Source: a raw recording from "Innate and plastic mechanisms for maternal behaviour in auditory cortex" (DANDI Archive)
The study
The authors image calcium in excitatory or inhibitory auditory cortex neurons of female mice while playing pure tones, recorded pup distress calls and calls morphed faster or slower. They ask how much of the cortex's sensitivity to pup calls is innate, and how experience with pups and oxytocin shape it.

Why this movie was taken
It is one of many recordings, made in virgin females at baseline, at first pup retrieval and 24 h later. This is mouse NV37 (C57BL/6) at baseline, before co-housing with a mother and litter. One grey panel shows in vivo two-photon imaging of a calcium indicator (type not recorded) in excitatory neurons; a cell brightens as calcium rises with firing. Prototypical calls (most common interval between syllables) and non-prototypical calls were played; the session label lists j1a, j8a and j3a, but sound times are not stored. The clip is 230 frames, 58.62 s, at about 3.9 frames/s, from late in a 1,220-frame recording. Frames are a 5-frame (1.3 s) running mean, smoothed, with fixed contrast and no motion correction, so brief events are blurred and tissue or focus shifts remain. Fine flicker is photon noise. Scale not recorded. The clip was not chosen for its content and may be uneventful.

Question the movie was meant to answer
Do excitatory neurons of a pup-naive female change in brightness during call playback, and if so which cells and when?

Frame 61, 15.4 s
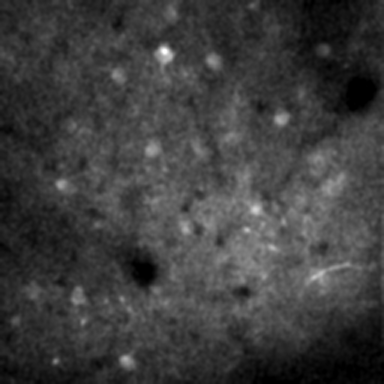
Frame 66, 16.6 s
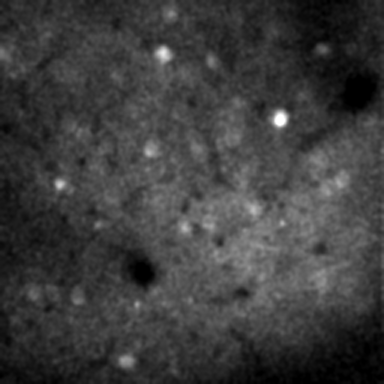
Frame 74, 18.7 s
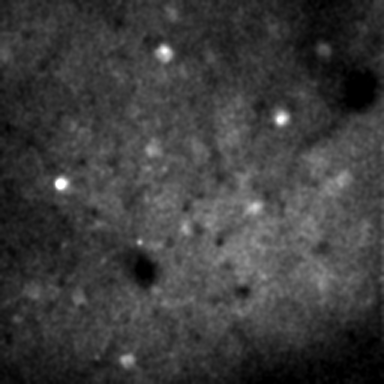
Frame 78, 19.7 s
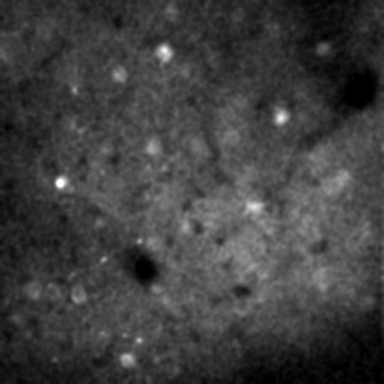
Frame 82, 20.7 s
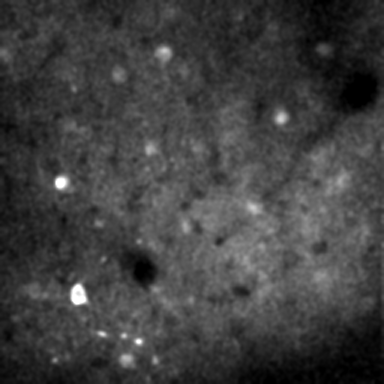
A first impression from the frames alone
Field-wide groups of puncta light together in separate epochs, and some of the same puncta return. Seen: small bright spots appear together at about 14.8-15.4 s, 19.7-20.7 s and 54.3-55.0 s, fading faster than most somata. A spot beyond the lower-edge cell appears in the first two epochs; one in the upper network appears in the second and third; one at the edge of the field appears in the first and third. At 54-55 s a bead just above the lower-edge cell becomes very bright while that soma stays steady. Established: axonal boutons and dendritic swellings show calcium signals with spiking or input. Inference: the puncta may belong to one branching axon, or to axons sharing input such as sound or arousal. Slight depth movement is a serious alternative, since small objects are most sensitive to it and rings sharpened near 19.7 s.

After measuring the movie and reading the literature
Small neuron-branch spots flicker together, mainly locally
Tiny spots, probably pieces of nerve-cell branches, brighten together for about a second on three occasions during pup-call playback; most are different spots each time, the coincidence is mainly local, and it looks like an ordinary feature of these recordings.

What could not be established comes first. Nothing here ties the spots to pup calls, arousal, or a particular axon: no sound times, behaviour, scale or depth record exist. The word 'field-wide' does not survive well. When only one site per 50 px is kept, the coincidence beats chance in 8 of 60 draws in this movie, although the same test usually detects an injected event recruiting a quarter of sites (16 of 20).

What is seen is simpler. Labelled neurons send thin branches through the imaging plane, and small spots rise at fixed places near 15, 20 and 54 s, last about a second and vanish. Bright events outnumber dark ones 76 to 4. Up to 10, 11 and 6 of 59 sites are active together in the three epochs, more than independently shifted traces give (p=0.0017 for the maximum). Correlation is 0.19 for sites under 25 px apart and 0.01 beyond 200 px: mostly local groups, probably pieces of the same process, which is inferred, not traced. Two of three named returning spots do return; the edge spot is absent from the first epoch. Overall return is at chance. The bead above the lower-edge cell brightens while that cell stays steady.

Could handling of the data have made it? The excerpt's 1.3 s running mean widens each event, making coincidence look tighter and lengthening decays, but time-shifted nulls carry the same averaging. Fixed contrast saturates one cell. Selecting three epochs by eye exaggerates the pattern; the whole-clip tests do not depend on it. Uncorrected movement is the real concern. Epoch 2 coincides with a one-pixel shift, and a motion model absorbs 40-58% of the variance of its four brightest spots. Against movement, position-matched frames lack the spots in all three epochs, and coincidence survives lateral-motion regression in six of six movies. A brief depth shift in epoch 2 is still possible.

That row of four lights with a nearby cell, but in a later session the cell fires while those places stay dark; the plane may differ.

All five other movies, and so four mice in total, show excess coincidence before thinning. After thinning it is clear in one, intermediate in another, weak in three. This is a common feature of six recordings counted, not a claim about auditory cortex at large. The nearest paper opened, PMC5519560, already reports correlated neuropil activity declining with distance. The source paper could not be opened. Real, ordinary, low interest.

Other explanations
(1) Depth or lateral motion: about 10% as main cause overall, about 15% for epoch 2. For: y-shift goes from -0.1 to about +1.05 display px (0.7 raw px) around epoch 2; a flexible motion model takes 40-58% of a-d variance (c falls from 130 to 62 grey, f from 68 to 29); coactivity there falls from 11 to 8 of 59; always-visible somata change slightly then (of 7, three up by 3-4 grey, two down by 3-5, two flat, nearly all within 1 SD); the vessel area is about 10% lower, though already from frame 73. Against: frames with matched lateral shift show no puncta in any of three epochs (a-d 60-115 vs -4 to 5 grey); event count does not track shift speed (r=-0.01) or reference similarity (r=-0.06), though it has r=-0.23 with vessel area; coincidence survives motion regression in 6 of 6 movies. No independent depth measure exists, so a brief depth shift is not excluded. (2) Noise or processing, <2%: 76 bright vs 4 dark. (3) a-d are dendrites of soma (78,294), about 20%. For: onsets 77-78 and 79. Against: in the later session of the same field (registration r 0.93-0.94) that soma fires at 138-165 while a-d reach only z 3.1-4.5, random places median 4.1; plane may differ. (4) One axon spanning the field, about 5%: members differ by epoch. (5) Shared sound or arousal drive: untestable; autocorrelation peaks differ among movies.

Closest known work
Nearest opened: PMC5519560 (passages): two-photon neuropil calcium in mouse V1 reflects axon and dendrite activity and is correlated across the field, falling with distance up to about 200 um. Same: small-process signal correlated and declining with distance. Differs: diffuse patches, visual cortex, gratings. Left as new: only that discrete spots in these auditory recordings do likewise, mostly locally; no new principle. PMC6664352 (passages): bouton and dendrite calcium reflects spiking, with slower decay expected in the soma; a review. PMC5614559 (passages): thalamic axon boutons in auditory cortex during tones, with same-axon clustering considered; labelled input and tuning. PMC4168681 (passages): auditory cortex network events; slice data. PMC8387235 (passages): related maternal study from the field using photometry, no puncta. Abstract only: PMC6737089 (A1 avalanches, cell bodies), PMC12488484 (corticostriatal boutons, same-branch boutons can diverge).

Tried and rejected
Field-wide synchrony after spatial thinning: 8 of 60 draws here, with a positive control finding 16 of 20 injected events. Repeating membership: chance. Shared sound period: peaks at 20, 62-63 and 84 frames here, not common to other movies. Assigning a-d to the nearby soma through the later session: no support. Vessel area as a depth proxy: slow drift, inconclusive. Could not be run: alignment to calls, arousal, process tracing, axial motion, and analysis of the unsmoothed raw frames.

